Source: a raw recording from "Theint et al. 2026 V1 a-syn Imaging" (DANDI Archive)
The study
Lewy body dementias involve alpha-synuclein aggregates in cortical neurons and impaired visual perception. The authors inject primary visual cortex (V1) of Thy1-jRGECO1a mice with alpha-synuclein pre-formed fibrils, which seed aggregates, or a control solution, and image the awake mice through a cranial window over the following months.

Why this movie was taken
It is one of many recordings of spontaneous or grating-viewing activity; nobody chose it for what it shows. It was made 5 months after injection, with the mouse awake, head-fixed and facing a black screen; the file does not say which injection it received. Two-photon imaging of upper-layer V1, depth not stated. Left: fluorescence of jRGECO1a, a calcium indicator that brightens in neurons and their processes when they fire; aggregates are not reported. Right: same field, dF/F against each pixel's 30th percentile in this clip, 0% (black) to +71% (white); faint flickering grain is photon noise. Pixels 1.1 µm. 150 frames, 0-59.6 s, about 0.4 s apart, each averaging 4 raw frames taken at 10 Hz, so brief events are blurred. Rigidly aligned; motion in depth remains. The clip is an excerpt (raw frames 1031-1630 of 3000).

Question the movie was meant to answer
Which neurons are active without visual stimulation, how often and how strongly, and does alpha-synuclein pathology affect this activity?

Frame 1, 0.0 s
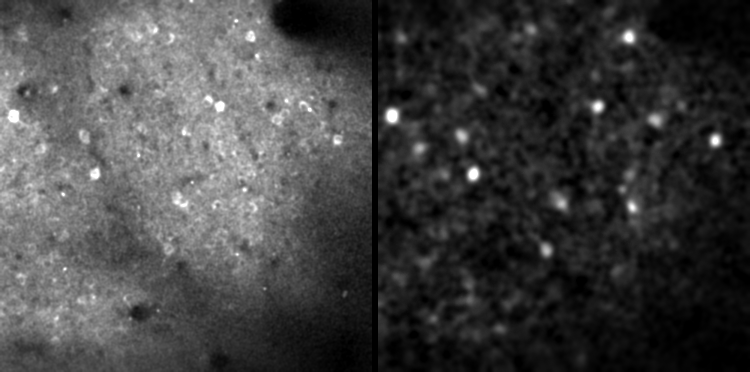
This is a patch of upper-layer mouse V1, probably layer 2/3, where Thy1-driven jRGECO1a sits mostly in excitatory pyramidal neurons. Spikes open voltage-gated calcium channels, and the calcium that enters brightens the indicator. In lightly anaesthetised Thy1-jRGECO1a mice the somatic signal halves within about 0.11-0.18 s of a response peak (PMC6181368), so a bright soma here probably fired within the last half second or so, likely as a burst. The cell bodies, some of them rings around a dimmer nucleus, lie in neuropil, a felt of labelled dendrites and axons. The dark round gaps and the large shaded areas are probably blood vessels and their shadows.

With only a black screen in view, firing should come mainly from recurrent cortical input, thalamic drive and arousal or movement signals. The recording asks which neurons fire this way and how strongly. Synuclein aggregates could shift that balance, but this animal's injection is unknown and aggregates are unlabelled.

At the start the network is moderately active. About a dozen scattered somata stand above their own baselines, six at or beyond +71%, and the neuropil is raised by about 10%, which suggests some shared drive. The active cells are intermingled with silent ones, so the population is not firing as a block. Their firing must have begun at or before this frame, so its onset is unseen.

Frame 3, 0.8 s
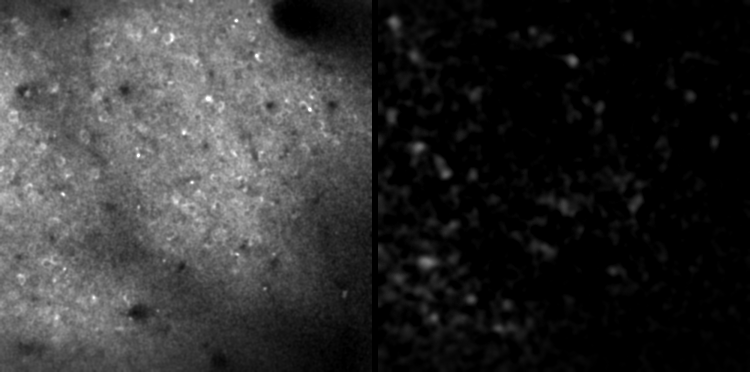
V1's activity subsides within 0.8 s, and calcium clearance after a fall in shared firing can account for it. By 0.4 s the brightest somata have dimmed yet remain distinct, as expected when firing slackens and pumps and exchangers extrude calcium while the indicator releases it. The set of active cells is also turning over: a soma beside one of the fading cells on the left brightens at 0.4 s, and another in the upper field appears then and persists weakly at 0.8 s.

Between 0.4 and 0.8 s nearly all the somata fade together and the neuropil falls from its raised level to about baseline, least in the lower left. The small bright puncta and dark vessel gaps stay about as bright and sharp as before, so neither a large depth shift nor weaker illumination explains the fall. It is most likely a real drop in calcium across many dendrites and axons. A quiet soma hardly differs from the neuropil around it, so its outline goes when its calcium does. Whether input lapsed or arousal changed cannot be seen.

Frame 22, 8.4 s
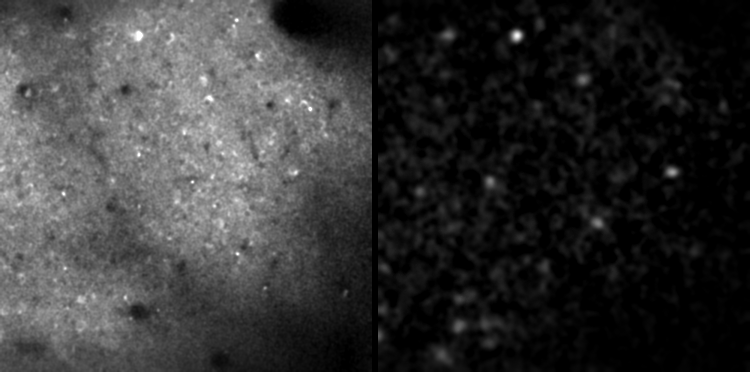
V1 first dips further, then returns to sparse firing that turns over quickly. The neuropil bottoms out about 6% below baseline at 1.2 s with almost no active somata, and has recovered by 2.0 s. Puncta and vessel gaps hold steady throughout, favouring a brief network-wide lull over a change of plane. Active somata then appear singly among quiet neighbours, mostly different cells at each moment. A cell near the right-hand pair peaks at 4.8 s and is weak by 6.0 s, while one in the lower centre is bright at 7.2-7.6 s and dims at 8.0 s. Brightening and fading within a second or so fits brief spike bursts followed by calcium clearance.

An upper-field cell makes the clearest case for repeated bursting: it peaks at 2.0 s, fades completely by 2.8 s, peaks higher at 3.6 s, and rises a third time at 5.6-6.4 s.

At 3.2 and 6.0 s the neuropil also rises diffusely, perhaps from shared synaptic input or arousal, and is low again by 7.2 s. At 8.0 s an upper-left and a right-hand soma burst together; at 8.4 s the upper-left one is still at full strength while the right-hand one has dimmed.

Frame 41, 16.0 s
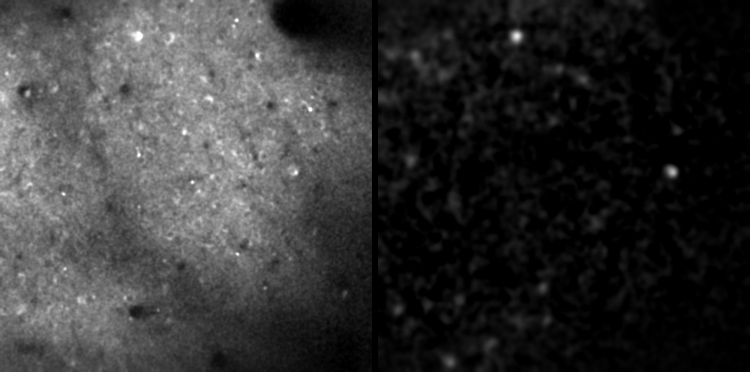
Spontaneous V1 firing now shows recurrence as well as turnover: the upper-left soma and a right-hand soma, both active at 8.4 s, are the two strongest again at 16.0 s, while most of the others active at 8.4 s are quiet. Repeated bursting by the same pyramidal cells would produce this, probably through favourable recurrent input or higher excitability. The upper-left soma keeps signalling to 9.2 s, is gone at 9.6-10.0 s, bursts again at 10.4 s and fades through 10.8 s, while the right-hand one is down by 8.8 s; their firing overlaps without being locked.

At 9.6 s and again from 11.6 to 12.4 s nearly all somata and neuropil drop together, the neuropil to as much as 10% below baseline. Puncta and vessel gaps keep within about 5% of their usual contrast, so these are probably real network lulls, when shared input fails for 0.4-1.2 s, and the missing somata are mostly silent cells. Between the lulls, at 10.8 s, two other left-side somata brighten, probably with brief bursts.

Neuropil rises diffusely at 14.8 s, through shared input, then subsides by 15.6 s.

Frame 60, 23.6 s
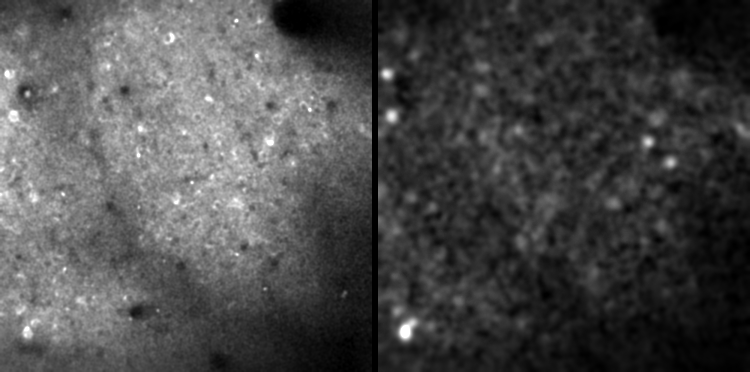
V1's active set has changed again: the two somata that dominated at 16.0 s are dim by 16.8 s, while neurons along the left edge and in the lower-left group take over from about the same moment. They stay bright while the rest of the field, neuropil included, drops to 6% below baseline at 17.2 s. The landmarks also dim by about a tenth at 17.2 s, so a slight movement probably adds to that frame, but the new set is already present before it and continues long after.

Two neighbouring left-edge neurons fire on separate schedules. The upper one is bright from 16.8 s, strongest at 17.6-18.4 s, while the lower is nearly silent until 18.4 s and peaks at 19.6 s. At 20.0 s only the lower is bright, at 22.4 s only the upper, and at 20.8 and 23.6 s both are strong. Such alternation probably reflects partly independent input, with bursts sometimes overlapping. The lower-left group is active from 16.8 s, weakens, then flares in one soma at 23.6 s, consistent with repeated bursting.

Neuropil rises toward the lower right at 20.0 s, the upper right at 22.4 s, and across the field at 23.6 s, by about 14%. That last rise, alongside several strong somata, could reflect shared input or arousal.

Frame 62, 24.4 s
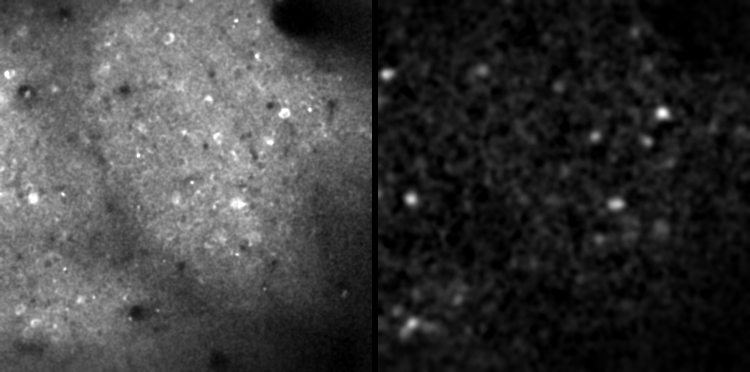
V1 passes activity to another scattered set of neurons within 0.8 s, while the diffuse neuropil rise subsides from about 14% to 7%. A left-side soma below the alternating pair is bright by 24.0 s and stays bright at 24.4 s. Two right-hand neurons, one upper and one nearer the centre, become strong only at 24.4 s. Their abrupt appearance fits new bursts with fast calcium entry. The upper left-edge neuron stays active throughout, through continued firing.

The neuropil's fall while these somata brighten shows that local spiking need not track the pooled signal of dendrites and axons, probably because that signal averages many inputs.

The lower left-edge soma loses half its signal by 24.0 s and is near baseline at 24.4 s, a pace that calcium clearance after the end of a burst easily allows when the indicator's signal halves in under 0.2 s (PMC6181368). Fixed landmarks do not change, so the turnover is better read as cells starting and stopping than as a shift of focus.

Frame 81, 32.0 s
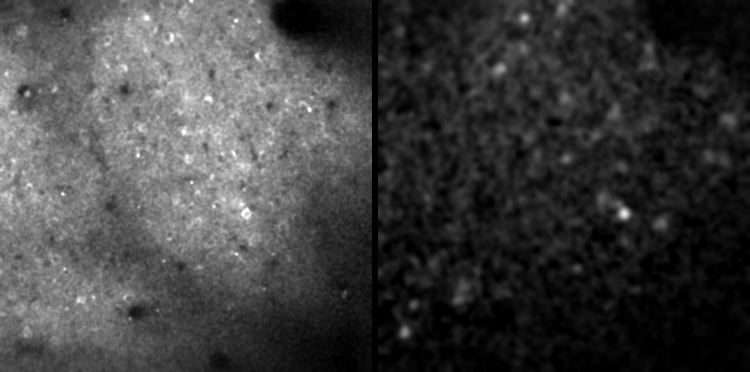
V1 drifts into a quieter spell, then recruits many neurons together before becoming sparse again. By 25.6-26.0 s the strong right-hand and left-side somata are near baseline and the neuropil has eased, with landmarks unchanged, so falling activity explains the lull. The lower-centre soma goes against it: it is bright at 24.8-25.2 s, dips, rises again at 26.0-26.4 s and is strongest of all at 27.2 s, before fading by 28.0 s. That is repeated bursting by one spot of cytoplasm, or by two touching cells, while its surroundings stay quiet.

From 29.2 to 30.0 s about a dozen scattered somata and the neuropil rise together, more consistent with shared cortical input or arousal than with isolated bursts. By 30.4 s the neuropil has fallen, and at 30.8 s a different left-side neuron dominates.

At 32.0 s neuropil rises again, mainly in the upper field, and a neuron beside the earlier lower-centre cell becomes strongest; its ring was already faintly visible at 31.6 s, as in a building burst. A lower-left soma, strong at 28.0 s, peaks again at 30.0-30.4 s and 31.2-31.6 s, so it fires repeatedly amid the turnover.

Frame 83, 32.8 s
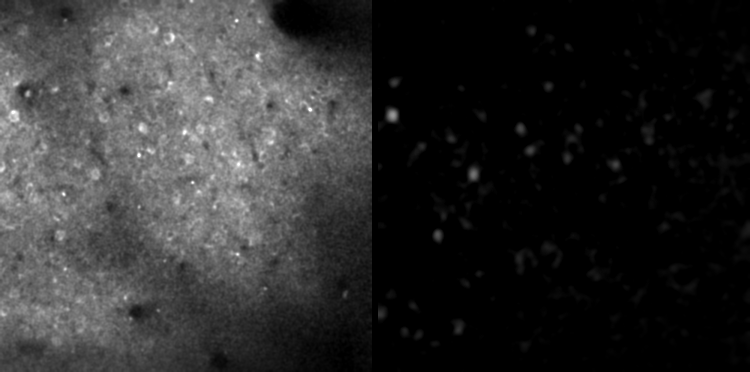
V1's active set turns over again, and then the whole network quiets. By 32.4 s neuropil has begun to fall, the lower-centre ring cell has dimmed to a faint ring, and a different soma left of centre has brightened, probably with a new burst. That soma stays visible but dimmer at 32.8 s, compatible with calcium clearance after brief firing. The ring cell's rise, peak and fading in successive samples at one place is the sequence a single burst should give.

At 32.8 s the neuropil drops across almost the whole field, to about 4% below baseline, while several left-side somata stand out, including the left-edge and left-of-centre neurons that were among the brightest at the start of the clip. Puncta and vessel gaps are unchanged, so this is probably a real fall in pooled synaptic and dendritic calcium during which a few cells keep firing. A low neuropil also makes modest somatic signals easier to see. The return of the same left-side cells points to shared input that favours them.

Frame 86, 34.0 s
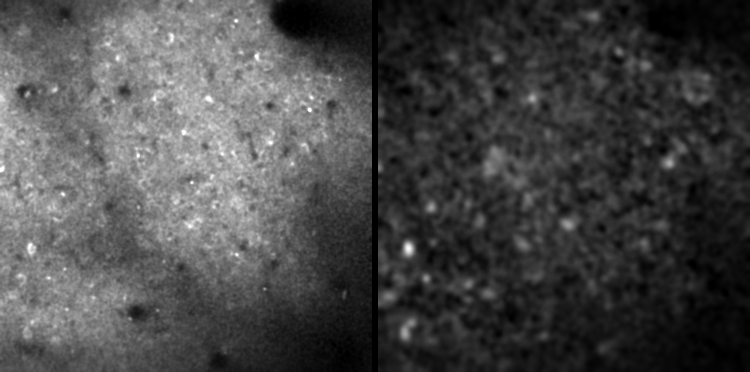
V1 swaps active cells again while its neuropil climbs from the 32.8 s low to a field-wide rise of about 13% by 34.0 s. The recovery begins in the lower left at 33.2 s and spreads across most of the field. With the landmarks constant, this is probably shared input returning unevenly before it reaches the whole patch, from cortical activity or arousal. The left-side soma that stood out at 32.8 s is still bright at 33.2 s and falls back by 33.6 s, a fade quick enough for the indicator after firing stops.

A lower-left neuron gives the best candidate for a new burst: its ring is weak at 33.6 s and strongest at 34.0 s, well above the neuropil around it. A right-hand soma is bright at 33.2-33.6 s and sinks toward the rising neuropil by 34.0 s, compatible with brief firing. A diffuse patch left of centre at 34.0 s lacks a clear cell body, so it may be local dendrites and axons or an out-of-focus neuron.

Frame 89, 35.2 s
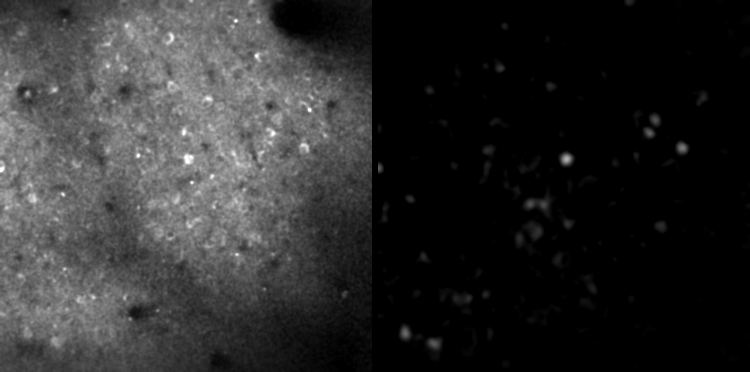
V1's active cells turn over again, then the network falls into another lull. Neuropil stays raised through 34.8 s, then drops across nearly the whole field by 35.2 s, from about 11% above to 5% below baseline. Puncta and vessel gaps do not change with it, so the fall is probably a real, shared stop in input, fast enough only because this indicator clears in a few tenths of a second.

The lower-left neuron that peaked at 34.0 s is a dimmer but still recognisable ring at 34.4 s and is gone by 35.2 s, which is what a burst followed by calcium clearance should look like.

A right-hand soma, the one active at 33.2-33.6 s, brightens more strongly at 34.8 s and remains visible, dimmer, at 35.2 s, so it has probably burst twice. A central neuron becomes strongest only at 35.2 s, firing as the network around it goes quiet. The diffuse patch left of centre persists and breaks into smaller spots by 34.8 s before nearly vanishing, suggesting local processes or several cells near focus.

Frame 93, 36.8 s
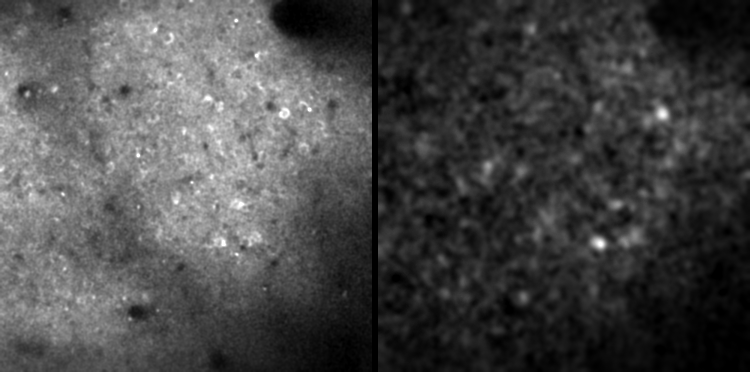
V1 goes from a shared lull to a field-wide rise with a few strong somata. At 35.6 s neuropil is still about 6% below baseline and almost every soma has faded, including the central neuron from 35.2 s, which leaves only a faint ring. Losing most of a signal within 0.4 s is expected here when a cell stops firing, and the right-hand soma's continued decline fits the same end of a burst. The fixed landmarks are as sharp as before, so the quiet is probably real.

Neuropil returns to about baseline at 36.0 s, then climbs across most of the field to about 13% at 36.8 s, strongest toward the upper right. Shared cortical input or arousal probably drives this.

A soma right of centre flashes at 36.4 s and is half gone by 36.8 s. By then an upper-right ring cell and a lower-centre neuron dominate, both near baseline at 36.4 s and rising well above the surrounding neuropil, so they have probably just fired as the shared input peaked.

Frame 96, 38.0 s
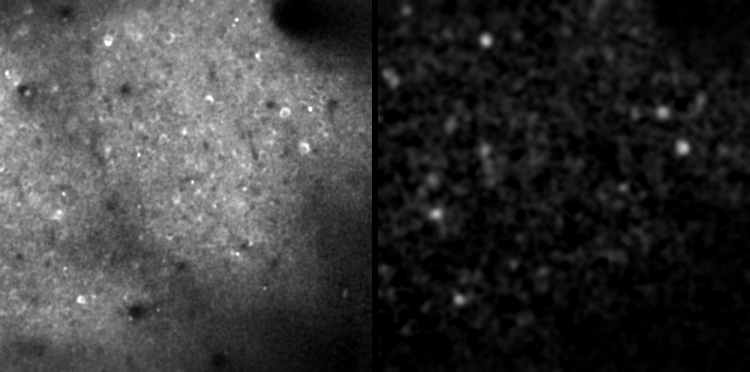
V1's activity moves from the right and lower-centre cells to a scattered, mostly left-side set, and several neurons give clear burst time courses. The upper-right ring cell stays bright through 37.2 s and then dims while keeping its ring to 38.0 s, as expected when a burst ends, or firing slows, and calcium is cleared. The lower-centre neuron fades at 37.2 s and is gone by 37.6 s, a decline the indicator's fast decay allows. A left-of-centre neuron, building since 36.8 s, peaks at 37.2 s and fades step by step to 38.0 s.

At 37.6 s an upper-left soma, a left-edge pair and a lower-left soma stand out together, probably from shared input while neuropil is still raised. All weaken by 38.0 s but most remain visible, compatible with calcium decay.

Neuropil falls by 38.0 s while a right-hand soma below the ring cell keeps brightening, favouring its own firing over a shared rise.

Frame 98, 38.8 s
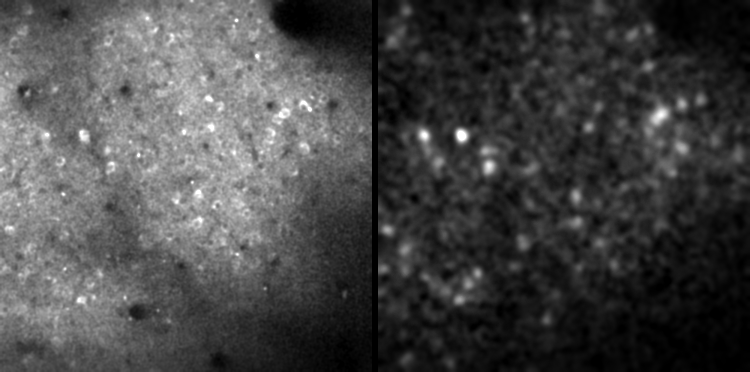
V1 recruits its largest set of visibly active cells so far as shared activity rises again, replacing many of those bright at 38.0 s. Neuropil climbs to about 12% by 38.8 s with some two dozen somata above their surroundings. The upper-left soma and a left-side soma from 38.0 s lose their signal by 38.4 s, as cells can when they stop firing, while several rings brighten in a right-hand cluster. Fixed puncta and vessel gaps do not move or dim, so these are probably exchanges of firing cells driven by shared input rather than a new plane.

The right-hand soma that was brightening at 38.0 s drops to the neuropil level at 38.4 s and brightens again at 38.8 s, which fits two short bursts.

The strongest new burst is in a left-side neuron that appears at 38.4 s and reaches the display ceiling at 38.8 s, joined by a neighbour nearer the left edge. Beside it, one soma dims as the one below brightens, through separate firing. The lower-left soma persists, then dims with its outline still visible, compatible with calcium clearance.

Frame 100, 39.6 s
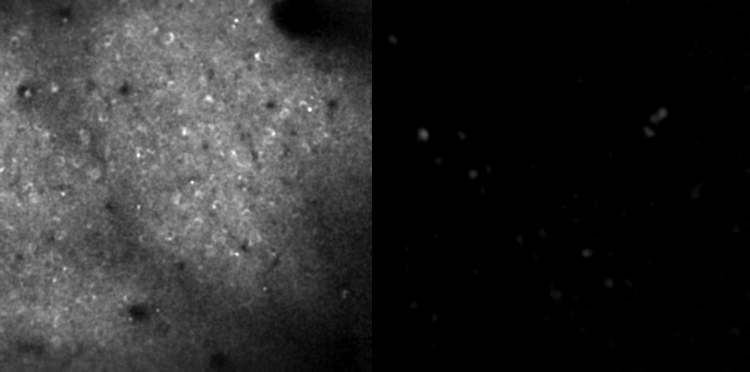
V1 falls abruptly from one of its most active moments to near-silence. By 39.2 s neuropil has eased modestly. The left-side neuron from 38.8 s dims while keeping a fainter ring, supporting firing followed by calcium clearance. The soma nearer the left edge is at its strongest, a neuron just below it rises strongly, and the upper-right ring cell peaks again, each probably with its own burst. A lower-right ring cell appears only at 39.2 s, through brief firing.

Neuropil then drops from about 8% above to 8% below baseline within 0.4 s, and nearly all somata fade with it. Puncta and vessel gaps stay at full contrast, so neither movement in depth nor weaker illumination accounts for it. Many neurons probably lost a shared drive at the same moment, by withdrawal of excitation or a wave of inhibition that this indicator, absent from most interneurons, would not show. The left-edge soma and a few right-hand cluster cells remain weakly above baseline, most likely residual calcium from their 39.2 s bursts.

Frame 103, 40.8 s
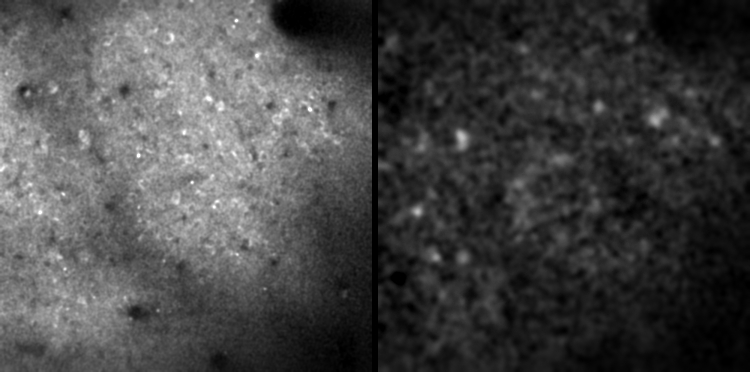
V1 stays quiet for another 0.8 s, reaching its lowest level yet, then much of the population switches back on. At 40.0 s neuropil is about 11% below baseline and even the left-edge soma and right-hand cluster have lost their residual signal. At 40.4 s only faint signal returns, mainly in the central and lower-right neuropil. By 40.8 s neuropil stands 12% above baseline, a swing of some 18% in 0.4 s. The same puncta and vessel gaps are visible at full contrast before, during and after, so a moving plane does not explain the sequence; a brief network pause ended by strong shared input does, perhaps with a change of arousal.

A left-side soma, the one that burst at 38.8 s, stands out most at 40.8 s after near-silence at 39.6-40.4 s, so it has probably started a new burst. The right-hand cluster also returns, fitting renewed firing by the same cells. The left-edge soma that outlasted the first drop is only weakly raised. A lower left-edge soma and a lower-left pair brighten only with the field-wide rise, so they are weaker burst candidates.

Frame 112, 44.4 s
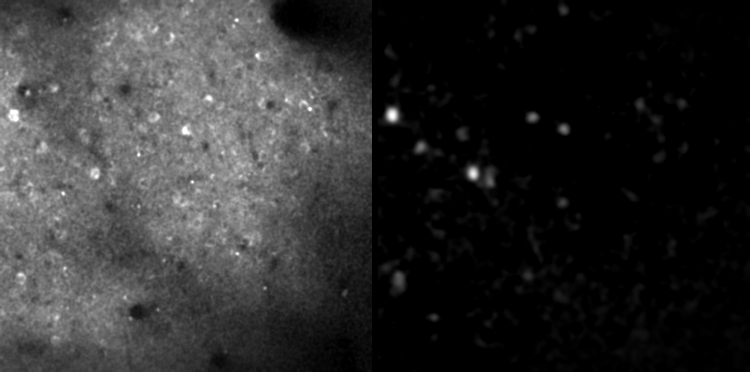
V1's rebound peaks at 41.2 s with the neuropil about 17% above baseline, and with it a left-side soma, its neighbour nearer the left edge and a central upper neuron all reach the display ceiling. The left-side soma sinks by 42.0 s and reaches the ceiling again at 42.4-42.8 s before fading by 43.2 s, two bursts about 1.2 s apart in one cell. A right-hand cluster soma, raised since 40.8 s, is strongest at 42.0 s.

A second shared burst gathers at 43.6-44.0 s. A central neuron brightens at 43.2 s, is at the ceiling by 43.6 s, then dims by half at 44.4 s, a good match to a burst followed by calcium clearance. Left-edge and left-of-centre somata join at 43.6 s, an upper-field group by 44.0 s, perhaps through shared recurrent input or arousal.

By 44.4 s the neuropil has dropped to about 3% below baseline and the upper group has nearly vanished, with landmarks unchanged, so shared drive has probably lapsed again. The left-edge and left-of-centre somata nevertheless stay near their peak. Calcium left over from 44.0 s should have halved at least once, so they probably keep firing into the lull.

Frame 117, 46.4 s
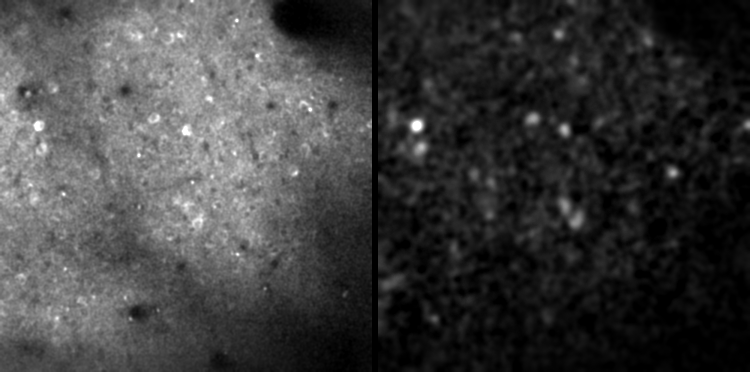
V1's shared burst breaks up into separate somatic time courses, then a new strong signal arrives with a field-wide neuropil rise. The left-of-centre soma stays bright through 45.6 s and is weak by 46.0 s. With an indicator that halves in under 0.2 s (PMC6181368), a plateau of about 2 s needs continued firing, and the final drop shows how quickly the signal clears once firing stops. The left-edge soma fades by 45.2 s but partly returns at 46.0 s, through another small burst.

Two neighbouring central somata roughly trade visibility, one stronger at 44.8 s and the other at 45.6 s, while fixed puncta close to them do not change. Separate small bursts are the simpler reading, although both signals are modest.

At 46.4 s a left-side soma undetectable at 46.0 s reaches the display ceiling, and a lower-centre pair joins it as neuropil climbs to about 8%. Shared input or arousal probably drives these together. A right-hand soma already faint at 46.0 s strengthens in place.

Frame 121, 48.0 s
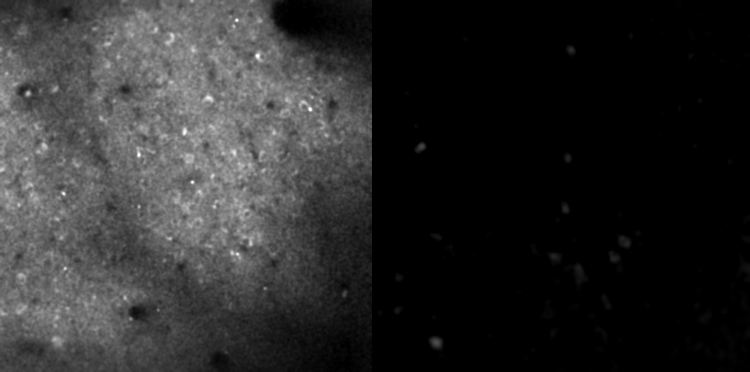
V1 gives some of its best evidence here for cells firing on separate time courses, before another shared lull. The left-side soma from 46.4 s is at full strength at 46.8 s, then dims stepwise through 47.6 s, while its lower neighbour, about 26 µm away, strengthens to its own peak at 47.6 s. That graded handover fits slowing firing and calcium clearance in one neuron and a growing burst in the other.

An upper-field soma that flares at 46.8 s also declines over successive samples, and a left-of-centre and a lower-left soma peak at 47.2 s and leave weaker signals in place, all compatible with brief bursts. The right-hand soma that strengthened at 46.4 s is gone by 46.8 s, as a very short burst would be.

By 48.0 s nearly all somata and the neuropil fall together, the neuropil from about 7% above to 8% below baseline. Puncta and vessel gaps hold their contrast, so the silence is probably real and shared, and the few faint somata left, including one in the lower left, may be the only cells still firing.

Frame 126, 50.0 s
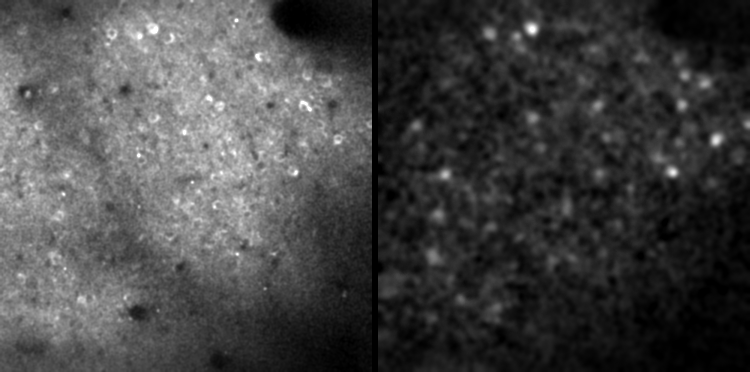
V1's neurons brighten together twice in 2 s, separated by a deep shared lull, and one right-hand cell offers good evidence of a real burst. That soma is weak at 48.4 s and at the display ceiling at 48.8 s, then back to low levels at 49.2 and 49.6 s with its raw outline still recognisable. Such a sequence fits rapid calcium entry followed by clearance. A close neighbour flares with it and is gone by 49.2 s, a shorter burst probably triggered by the same input.

Neuropil sinks to about 11% below baseline at 49.2 s while the landmarks stay bright and sharp, so the population probably fell quiet rather than out of view. A left-edge soma and a central one nevertheless stay visible at 49.2 s and fade by 49.6 s. A left-of-centre soma is visible at 48.4 and 49.2 s but weaker between, through two small bursts.

One lower right-hand soma stands out during the 49.6 s low and strengthens at 50.0 s, making new firing likely; it leads the field. An upper-field group then brightens alongside widespread neuropil, through shared input or arousal.

